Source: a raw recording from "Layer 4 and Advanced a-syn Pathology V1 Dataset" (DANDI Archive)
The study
Mouse primary visual cortex (V1) was injected with alpha-synuclein preformed fibrils, which seed Lewy-like aggregates, and neuronal calcium was later imaged in living mice. Layer 4 was followed at 3-6 months after injection in Scnn1a-Cre:GCaMP8s mice, and advanced pathology at 11-13 months in Thy1-jRGECO1a mice.

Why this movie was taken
It is one of many runs collected to follow activity; nobody chose it for what it shows. It is a visual stimulation run (labelled DG, read as drifting gratings) 5 months after injection. Stimulus times are not stored, and the file does not say whether this mouse got fibrils or was a control. Two-photon imaging of GCaMP8s, mainly in layer 4 excitatory neurons; it brightens when they fire and does not label aggregates. Left: fluorescence. Right: dF/F of the same field against each pixel's 30th percentile, black 0% to white +61%; fine speckle is noise, embossed edges are motion. Raw rate 10 Hz, 4 frames averaged, so 0.4 s per frame; 59.6 s excerpt (raw frames 523-1122 of 1500). Rigidly aligned, smoothed, fixed contrast; bleaching not corrected. Scale not recorded; orientation uncertain.

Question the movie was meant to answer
Which cells in this field change their calcium signal during the run, when, and are the changes shared or separate?

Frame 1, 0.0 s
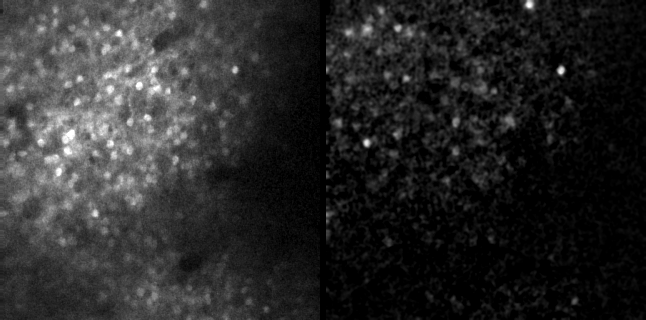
This is layer 4 of a living mouse's visual cortex, where small, densely packed excitatory neurons receive visual input from the thalamus and from one another, then pass it mainly to layer 2/3. When one of these neurons fires, calcium enters through voltage-gated channels and binds GCaMP8s, which brightens quickly and dims over the following fraction of a second or longer as calcium is cleared. In mouse V1 generally, gratings drive subsets of cells according to orientation and direction, while running and arousal can shift many together. The run lets us ask whether these cells change calcium separately or in concert; it cannot show aggregates, and whether this mouse received fibrils is unknown.

At this moment activity is sparse. A few somata stand well above their own baselines, including an isolated cell at the thinly labelled margin and one beside the brightest cluster, with a looser group of weaker responders elsewhere. Most neurons, and the neuropil between them, are near baseline. Several of the brightest cells show little dF/F, so their brightness probably reflects high indicator expression or steady calcium rather than a current burst. The cell-free dark patches are probably blood vessels; the dim flank may have less labelling or lie outside the layer.

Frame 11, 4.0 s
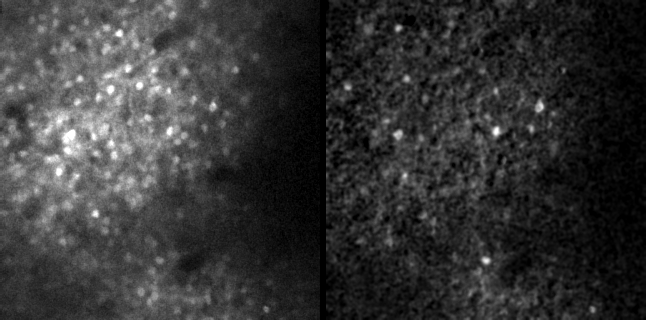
Activity passes from one small set of layer 4 neurons to another, with no shared burst. The margin cell and the cell beside the brightest cluster return to near baseline within about two seconds, a decay that probably combines calcium clearance with GCaMP8s unbinding once firing stops.

Other neurons start at different times and last for different lengths. One at the top of the field is strong from 0.4 to 2.8 s and fading by 4.0 s, while a neuron in the field corner is bright only at 0.4-1.2 s, with a weaker return at 4.0 s. A cell near the lower vessel switches on by 1.2 s and is still raised. A more central cell rises from about 2 s as a neuron in the sparsely labelled lower field gives a brief peak, a member of the brightest cluster is up by 2.8 s, and a cell near the labelled margin appears only now. Signals held for seconds probably reflect repeated firing, since a single brief burst should fade sooner.

This turnover could reflect different tuning to changing gratings or spontaneous firing; a few seconds without stimulus times cannot separate them. The faint field-wide background fluctuates, and tissue motion contributes around 3 s, so neither shows shared activation.

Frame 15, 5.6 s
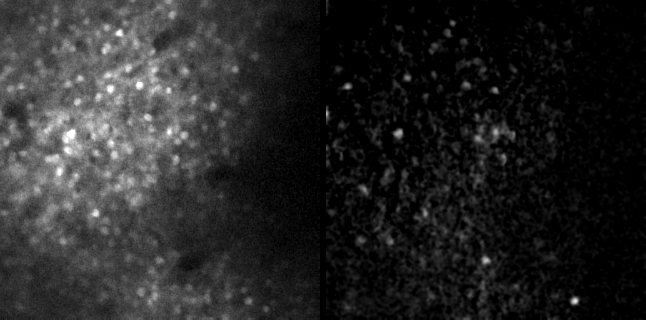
A small group of neighbouring layer 4 neurons now becomes active together, the first sign of local sharing in this excerpt. Around the central cell, a diffuse glow and several somata rise from 4.4 s, are clearest at 4.8-5.2 s and are weaker at 5.6 s, while the central cell itself has already fallen from its 4.0 s level. The glow probably comes from dendrites and local axons of labelled neurons, or from active cells just out of focus; common input or recurrent excitation could produce it.

Elsewhere, timing stays individual. The labelled-margin cell fades within about a second, the cell by the lower vessel weakens after 4.8 s, and the bright-cluster member stays raised. A neuron in the lower patch switches on at 4.4 s and remains strong.

The background drops across much of the field at 5.6 s, after edge patterns indicate tissue movement, so a focal shift is as plausible as quieter neuropil.

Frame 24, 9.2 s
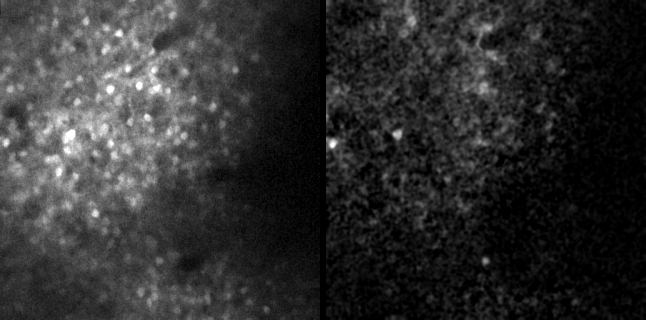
Layer 4 returns to mostly individual firing, and some neurons show separate active episodes. The central group's shared glow fades by 6.4 s, so that event was brief, and the lower-patch neuron falls to about a third of its peak by 6.8 s and then lingers weakly, more slowly than the sensor alone should allow. The cell beside the lower vessel, which had been weakening, climbs again to a peak around 7.2-8.0 s before falling, probably because its firing resumed.

Three other neurons overlap without matching. One below the bright cluster, modestly active around 4 s, builds again from 6.4 s to 7.2 s, while one higher in the dense region and one near the labelled margin are clearly raised at 7.2 s. All are much weaker by 8.8 s. The bright-cluster member dims as a close neighbour rises, then recovers by 8.0 s, so proximity does not force these cells to fire together.

At 9.2 s a neuron at the field edge switches on, and somata with surrounding neuropil below the upper vessel brighten together. Common input could explain that patch, but the vessel's sharp rim suggests movement also contributes.

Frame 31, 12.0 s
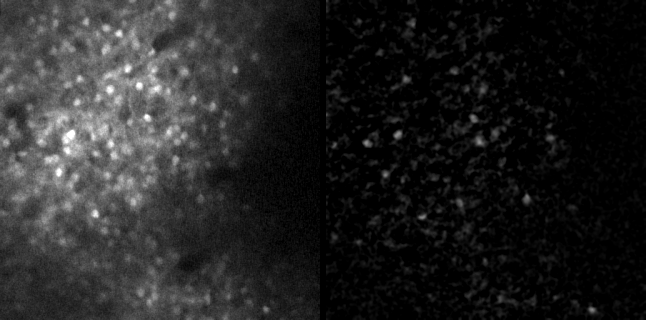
The patch below the upper vessel develops into a brief local co-activation. At 9.6 s several layer 4 somata there and toward the centre stand out together above a diffuse glow about twice the field's level, which strengthens the case for shared input, although the vessel rim still shows movement. By 10.0 s the glow has largely gone, but one central neuron stays bright before weakening by 10.4 s. These cells therefore share an onset more than a duration, probably because their firing outlasts the common drive by different amounts.

Elsewhere, timing differs. A neuron at the top of the field, silent until 9.2 s, peaks at 10.0 s and fades over the next two seconds. The edge neuron fades faster, mostly within about half a second, while the lower-vessel cell peaks at 10.4 s and is near baseline by 12.0 s, a third episode. The bright-cluster member weakens around 10.0-10.4 s and strengthens by 11.2 s, now alongside a close neighbour, so these cells can overlap without being locked together. A neuron near the labelled margin is also raised from 11.2 s.

At 12.0 s the background falls field-wide as the cells blur slightly, more consistent with tissue movement or a focal shift than collective silencing.

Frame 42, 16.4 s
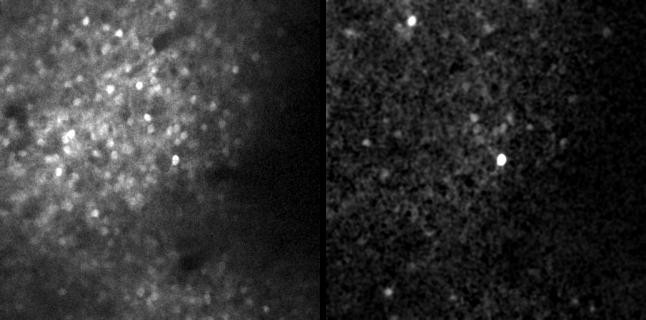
Layer 4 recruits a loose, longer-lasting central ensemble, then activity narrows to a few strongly driven neurons. A second central neuron, near the one active at 2-5 s, and several somata around and above it are raised together at 13.2 s and overlap through 15.6 s. A local glow accompanies them at 13.2 s, about twice the field's level, so neuropil probably joins at the start; it cannot be followed at 14.0 s, when the whole field dims by about 9%. This neuron peaks at 13.2 s and again, similarly, at 15.6 s. Common input with individual differences in drive would explain this, though tissue movement adds edge patterns at 15.6 s.

Other neurons keep their own timing. One at the field corner peaks at 12.8 s, about twelve seconds after its first response, and fades over about two seconds, while the bright-cluster member declines after 13.6 s. A neuron at the top climbs from 14.4 s and stays very bright to 16.4 s, probably through repeated firing. At the lower edge of the dense region, a neuron modestly active at 12.8 s surges between 16.0 and 16.4 s, probably in a burst, without matching surges in its neighbours. The faint field-wide rise at 16.4 s could be neuropil activity or a focal shift.

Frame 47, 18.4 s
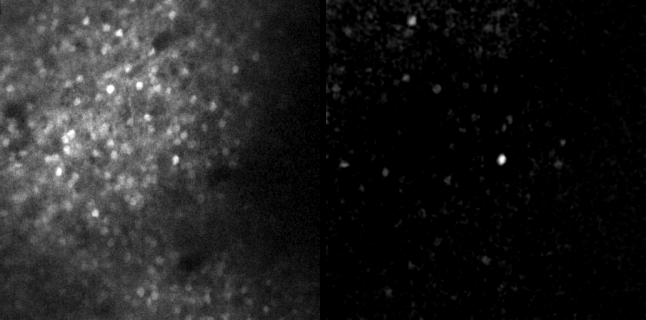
Activity stays with a few strongly driven layer 4 neurons while the central ensemble dies away. Its main central cell is near baseline by 17.2 s. The neuron at the lower edge of the dense region, which saturates the dF/F display, holds at roughly 100% above baseline in fluorescence through 17.6 s, then drops to about two thirds of that at 18.0 s and half at 18.4 s. The plateau probably reflects sustained firing, and the fall slower or interrupted firing as calcium is cleared. The top neuron declines gradually from 16.8 s, so the two overlap without ending together.

Two neighbours above the centre, both members of the fading ensemble, brighten once more together at 16.8 s. The field-wide rise at that moment may exaggerate this, but one weakens by 17.6 s while the other outlasts it slightly. As that second cell fades, a bright neighbour rises weakly at 18.0 s. Near the bright cluster, another neuron stays modestly raised from 16.8 s.

The diffuse rise at 16.8 s could include neuropil activity. The abrupt background loss at 18.4 s spares a strip along the top, which suggests movement or an imaging change rather than collective silencing.

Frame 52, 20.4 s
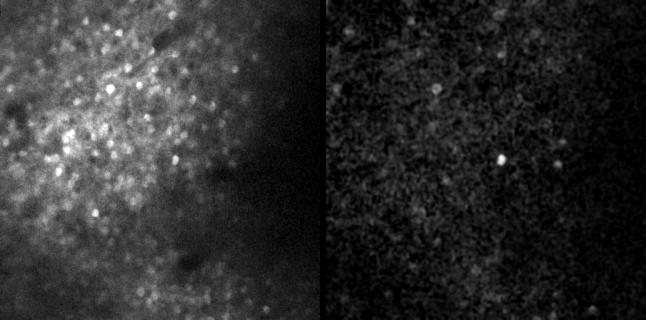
One neuron at the lower edge of the dense region fires again while its neighbours stay quiet. Its signal rebounds to about 80% above baseline at 19.2 s and is still near 55% at 20.4 s, four seconds after its surge, so the fall at 18.4 s was not lasting decay. Calcium clearance alone should have lowered the signal by now, so repeated bouts of spikes are probably replenishing it, driven by recurring input or spontaneous firing.

The top neuron fades to about a third of its earlier signal, while one near the labelled margin builds from 19.2 s and is still raised at 20.4 s. The cell beside the brightest cluster and a neighbour toward the vessel rise together at 19.2 s and are weak by 20.4 s, a small, brief co-activation.

The diffuse rise at 20.0-20.4 s could be neuropil activity, but a focal shift is possible because the background has been fluctuating field-wide. A faint ring on one bright soma does not clearly show firing.

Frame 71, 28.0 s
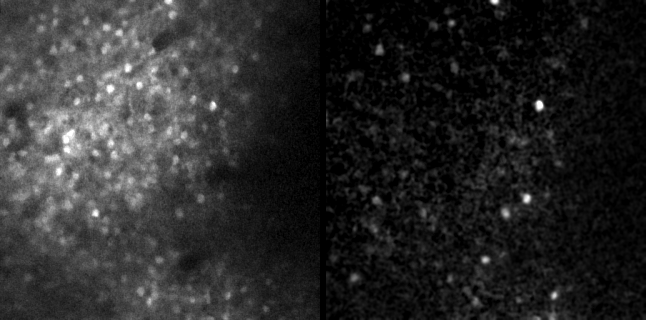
The long response of the neuron at the lower edge of the dense region finally ends, and layer 4 recruits a new, scattered set of cells. That neuron dips at 21.2 s, recovers by 22.0-22.4 s, stays strong through 24.0 s and falls to about a third within a second, blending into the background by 26.8 s. Once its firing stopped, calcium clearance probably brought the signal down. The corner neuron is modestly active again at 21.2-22.4 s, and the cell beside the brightest cluster peaks sharply at 23.6 s, about four seconds after its last response.

Recruitment then comes in steps. A top-edge cell is on from about 24.4 s. By 26.4 s a neuron near the labelled margin is very bright, having been near baseline at 25.6 s, and weaker somata across the upper field and the cell beside the lower vessel follow by 26.8 s. Two neighbours below the dense region rise together from 26.8 s, but one peaks at 27.2 s and is already weakening at 28.0 s while the other is still climbing. A lower-patch cell stands out at 28.0 s as a soma beneath the upper vessel falls. A stimulus change or arousal could drive this. Tissue movement at 24.0-25.6 s would fit arousal but does not establish it, and the diffuse rise at 26.8 s may be partly focal.

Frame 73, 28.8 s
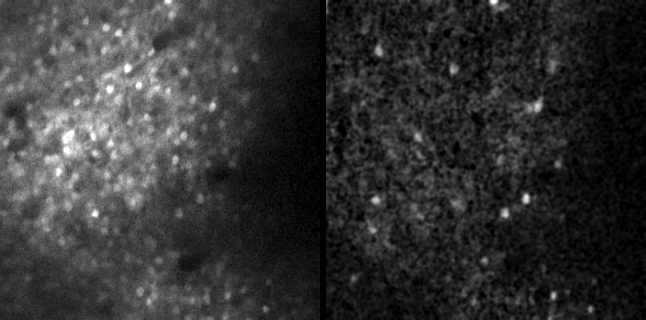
The staggered recruitment continues, with layer 4 neurons ending their responses independently as others join. The cell near the labelled margin drops by about a third between 28.0 and 28.8 s but is still clearly raised, so its firing has probably slowed rather than stopped; the one beside the lower vessel keeps fading as its calcium is cleared. The two neighbours below the dense region and the top-edge cell stay strong, and the lower-patch cell weakens only slightly, consistent with continued spiking. The pair's overlap suggests shared drive but does not prove a connection.

A neuron below the bright cluster strengthens through 28.8 s. A soma beneath the upper vessel brightens again, and others beside the bright cluster and in the far lower patch become clear only then, as the corner neuron begins a weak response. Another neuron is raised only at 28.4 s, probably a short burst.

The diffuse rise from 28.4 s could include neuropil activity, but changes along the field edge and a distorted margin-cell signal suggest movement contributes.

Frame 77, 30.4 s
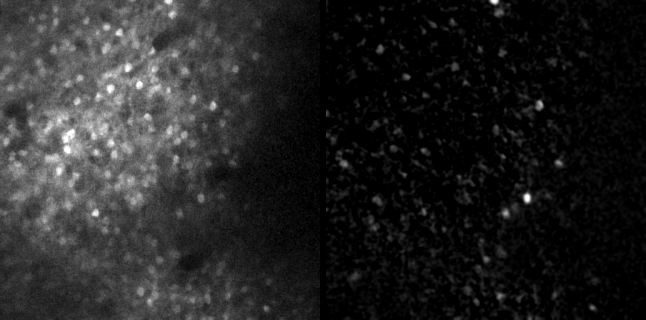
The recruited set narrows, and neurons that looked coupled separate. In the pair below the dense region, one cell strengthens and stays very bright through 30.4 s, while its neighbour weakens between 28.8 and 29.6 s and then holds a lower signal. Their overlap therefore probably reflects partly shared input, with stronger or longer firing in one. The top-edge neuron also remains active.

The soma beside the bright cluster is nearly gone by 29.2 s, and the neuron below that cluster fades by 30.0 s, as expected when firing slows and calcium is cleared. The cell near the labelled margin brightens slightly at 29.2 s and is still raised at 30.4 s, so it probably keeps firing at a lower rate. The corner neuron adds a weak response peaking at 29.2 s.

Single cells still join: one in the upper dense region flashes at 29.2 s, one at the thinly labelled margin strengthens from 29.6 s, and one at the opposite field edge appears at 30.0 s. The abrupt background loss at 30.4 s leaves the same somata with almost unchanged contrast, so the light lost is mostly diffuse. Quieter neuropil after the previous rise or a slight focal change would both fit, and the many faint somata then visible need not be newly active.

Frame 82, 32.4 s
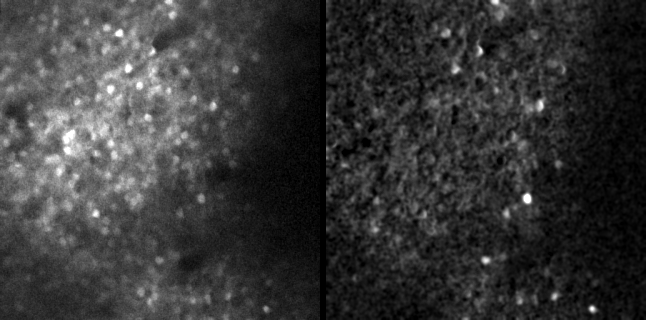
Layer 4 now combines persistent firing in a few neurons with new recruitment around them. The stronger cell of the pair below the dense region stays near the display ceiling, its neighbour holds a weaker signal, and the top-edge and labelled-margin cells remain raised, so repeated spiking probably keeps replenishing their calcium.

Two neurons in the upper dense region become clear together at 31.2 s. One surges at 31.6 s and is much weaker by 32.4 s, while the other stays moderately raised, again a shared onset with different firing. A lower-patch cell is raised from about 31.2 s, and the cell beside the lower vessel brightens sharply at 32.4 s.

The corner neuron also strengthens by 32.4 s. Its clear responses so far, near 0.8, 12.8, 21.2-22.4, 29.2 and now 32.4 s, lie about four, eight or twelve seconds apart. A repeating stimulus that drives it on some cycles could produce this, but five episodes cannot establish it.

A bright spot on the upper vessel's rim at 32.4 s may be movement. The diffuse rise from 31.6 s adds light around the somata more than within them, so neuropil activity is likely part of it, although a focal shift could contribute.

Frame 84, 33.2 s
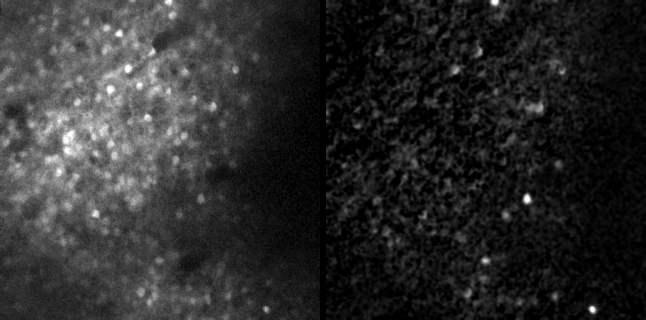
Layer 4 activity narrows again to a few strongly driven neurons as weaker responders drop out. The stronger cell of the pair below the dense region, the top-edge cell and the corner neuron stay very bright through 33.2 s, so repeated spiking probably keeps replenishing their calcium. The pair's weaker member remains modestly raised. The cell beside the lower vessel holds through 32.8 s, then dims slightly, perhaps as its firing slows.

One soma in the upper dense region is much weaker by 32.8 s and gone by 33.2 s while another there stays moderately active, and a lower-patch cell fades as a different one becomes clear at 33.2 s. The labelled-margin cell weakens and gains a second bright spot beside it at 32.8 s, either a neighbour joining or displacement of the same soma.

The background falls in two steps, but only back to about its usual level, so this is the end of the diffuse rise at 32.4 s rather than silencing. Decaying neuropil activity would do this, and some tissue movement, which changes the look of the brightest cluster, may explain part of the weaker losses.

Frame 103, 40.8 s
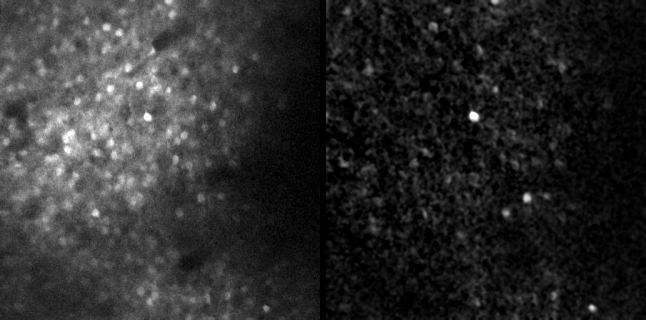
Layer 4 keeps one long-running response while others turn over, then a central neuron fires strongly. The stronger cell of the pair below the dense region dips to about a third around 36.0 s, recovers by 36.8 s and is still raised at 40.8 s, so repeated firing probably continues at a varying rate. Its neighbour drops out after 34.4 s and returns by 38.8 s, which again suggests partly shared drive.

The corner neuron fades from 34.4 to 38.4 s, with a small return at 36.8 s, and is bright again at 40.8 s. These times sit near a four-second spacing and support recurring, perhaps stimulus-linked input. The labelled-margin cell is single again from 34.4 s and fires once more at 38.8 s before ending near baseline.

Brief responses appear elsewhere. A soma on the upper vessel's rim peaks at 35.6 s, a neuron at the top is strong at 36.8-38.0 s, the cell beside the brightest cluster peaks at 37.6 s, and one dense-region neuron responds at 39.6 s. The central neuron surges at 40.4 s without comparable neighbours, probably a burst driven by its own inputs.

Background losses at 34.4 s, and at 38.4 s mainly over the upper dense region, dim somata nearly as much as their surroundings, so a change in the light reaching the detector is likelier than collective silencing.

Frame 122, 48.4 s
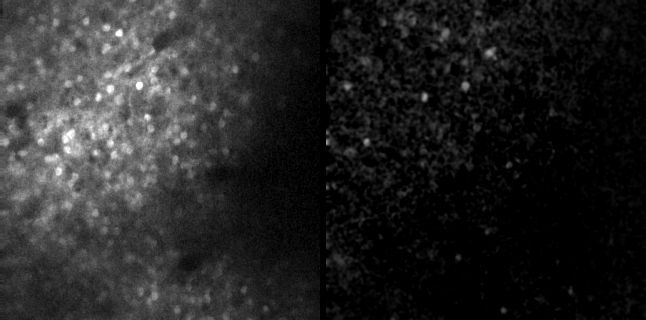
Layer 4 ends several long responses while a small central set takes over in staggered order. The stronger cell of the pair below the dense region is weak by 42.0 s and near baseline by 44.8 s, as expected once sustained firing stops and calcium is cleared. The corner neuron stays raised, with ups and downs, through 44.8 s and then fades. The central neuron stays strong to about 44.4 s and is near baseline by 46.4 s; its dip at 42.0 s coincides with blurring from tissue movement, so it may not reflect slower firing.

Two neighbours above the central neuron rise together at 43.2 s, but one soon weakens while the other strengthens at 44.4 s and lasts to 48.4 s. Another adjacent pair rises at 44.4-44.8 s; one reaches the display ceiling by 45.2 s and outlasts its partner. Partly shared input with unequal drive probably explains both. A neuron at the top is also raised at 44.8-46.8 s, and the cell beside the brightest cluster is strong for under a second from 43.2 s, probably a short burst.

The background collapse at 46.0 s dims somata, neuropil and vessel shadows alike by about 10%, with the same cells still visible, and then partly reverses. A shared loss of detected light is therefore likelier than collective silencing; its cause is not shown.

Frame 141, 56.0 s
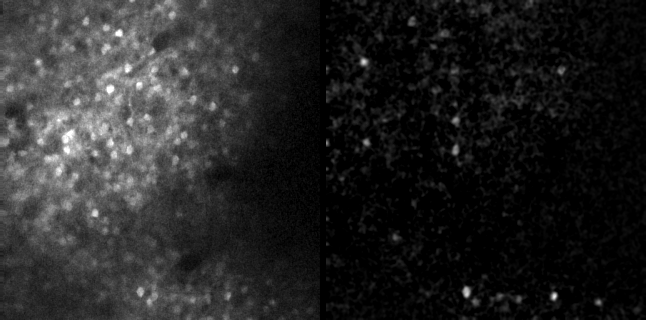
Layer 4's strongest responses shift to the lower patch, where a local group joins in staggered order. Two patch cells are modestly raised at 52.0 s, one continuing through 53.6 s, when two others become prominent; another is strong by 54.8 s. Three remain raised at 56.0 s, the farthest now weaker. Shared drive with unequal strength probably explains this, and the group stands out even through the 54.8 s background loss, arguing against a purely field-wide artefact.

The dense region stays mostly individual. One cell of the recent central set surges at 50.4-50.8 s and is near baseline by 52.0 s, probably a short burst. An upper cell responds at 48.8 s, is near the display ceiling from 51.2 to 52.8 s and is bright again at 56.0 s. One near the upper vessel is at the ceiling around 52.8-53.6 s, the cell beside the brightest cluster peaks at 52.8 s, and one near the labelled margin is strong only at 53.6 s. Two nearby central cells then rise together at 56.0 s.

The background losses at 49.6 s and 54.0-55.2 s reverse within a second or two. At 54.8 s somata and surroundings both dim by about 17% while the same cells stay in view, so a shared loss of detected light is likelier than collective silencing or a change of plane.

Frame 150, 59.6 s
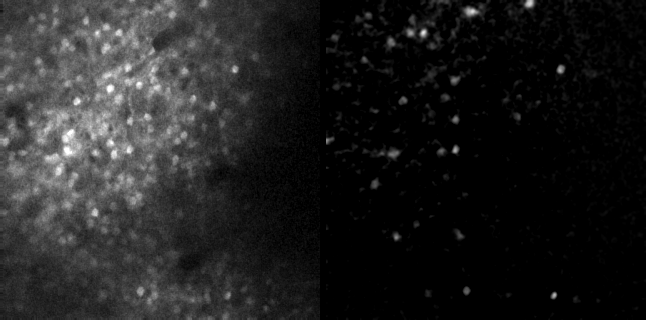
Layer 4 ends the excerpt with staggered recruitment across the dense region while the lower-patch group narrows. In that patch, the farthest cell is nearly gone by 57.6 s. Of the two strongest, one dips at 56.8 s, recovers at once and then dims from 57.6 s, while the other dips around 57.2-57.6 s and recovers, so their firing is not locked together.

The isolated margin cell climbs to a peak at 57.6 s and stays raised, probably through repeated firing, whereas another margin cell peaks at 56.4 s and decays over about a second. A neuron at the top is raised from 57.2 s, other upper-field somata begin joining by 58.4 s, and several, including top-edge cells, are strong at 59.2 s. The two central cells re-emerge then, with a third above them that weakens sooner. Common visual input or arousal could produce this overlap.

The diffuse rise at 57.2-58.4 s may include neuropil. Its abrupt loss at 59.6 s dims somata and surroundings alike, again suggesting a shared loss of light. Overall, activity here is mostly individual, with brief, partial sharing.

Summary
Layer 4 excitatory neurons combine thalamic and local input and relay the result mainly to layer 2/3. Spiking admits calcium, which brightens GCaMP8s until calcium is cleared. Through this minute, small and changing sets of neurons responded while most stayed near baseline.

Local groups appeared briefly around one central cell (4.4-5.6 s) and below the upper vessel (about 9.6 s), and a looser central ensemble lasted from 13.2 to 15.6 s. One neuron at the dense region's lower edge then stayed raised from about 16 to 24 s in several bouts, probably through repeated firing. A scattered set joined from 24.4-28.0 s and narrowed to a few persistent cells by 33.2 s, one of them raised until about 41 s. Activity passed to central neurons (40.4-48.4 s), to the lower patch (52.0-58.4 s), and finally to many upper-field cells (58.4-59.6 s). Field-wide losses, such as at 46.0 and 54.8 s, dim somata and surroundings by similar fractions while the same cells stay visible, so a shared loss of detected light is likelier than silencing. Fluorescence also drifts down by about 7% over the minute, which makes late dF/F backgrounds look emptier.

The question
Partly answered. Individual neurons clearly change at their own times: the isolated margin cell is strong at 0.0 s, near baseline at 12.0 and 28.0 s, and strong again at 57.6 s. Sharing is partial: the pair below the dense region starts together at 26.8 s, but by 33.2 s one member is far stronger. Wider overlap comes at 26.4-28.8 and 58.4-59.6 s. Across cells the mean pairwise correlation is only about 0.02, yet the number active together varies more than independently shifted traces would give, so firing is mostly separate with some common drive. One common element is a cycle of about four seconds: single-cell signals carry extra power at 0.25 Hz, about 1.7 times neighbouring rates. Four other grating-labelled runs show it too (1.6-2.3 times), but the one spontaneous run compared does not (1.0). This probably reflects the stimulus cycle. Without stimulus times or group identity, the movie cannot assign tuning or any fibril effect.

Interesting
First, the corner neuron follows the four-second cycle most clearly, with peaks near 0.8, 4.0, 12.8, 21.2, 29.2, 33.2, 41.2 and 44.8 s, as if driven on some cycles and not others. The diffuse field signal also varies at this period, by a few per cent. Gratings evoke strong neuropil responses in mouse V1 layer 2/3 (PMC5519560), so neuropil input is a likely part of it, although stimulus-linked movement remains possible. I am moderately confident in the rhythm, less in its cause. Aligning the full run to stimulus logs, or comparing it with grey-screen activity in the same mouse, would test it.

Second, neighbours often start together but end separately, as at 26.8 and 44.4-44.8 s. Shared input with unequal drive, or different adaptation, could explain this. I am moderately confident in the pattern but not the cause. Neuropil-corrected traces, trial-shuffled correlations and paired recordings could separate common input from connection.

Third, a few neurons stay raised for many seconds, notably at 1-11, 16-24 and 27-41 s. Recurrent dips and rebounds make repeated spiking likely, although slow calcium handling or altered excitability is possible. I am confident in the persistence, less so in the mechanism. Cell-attached recording during GCaMP imaging would test it, and comparing fibril and control mice, with post-mortem aggregate staining of the same cells, could ask whether pathology contributes.

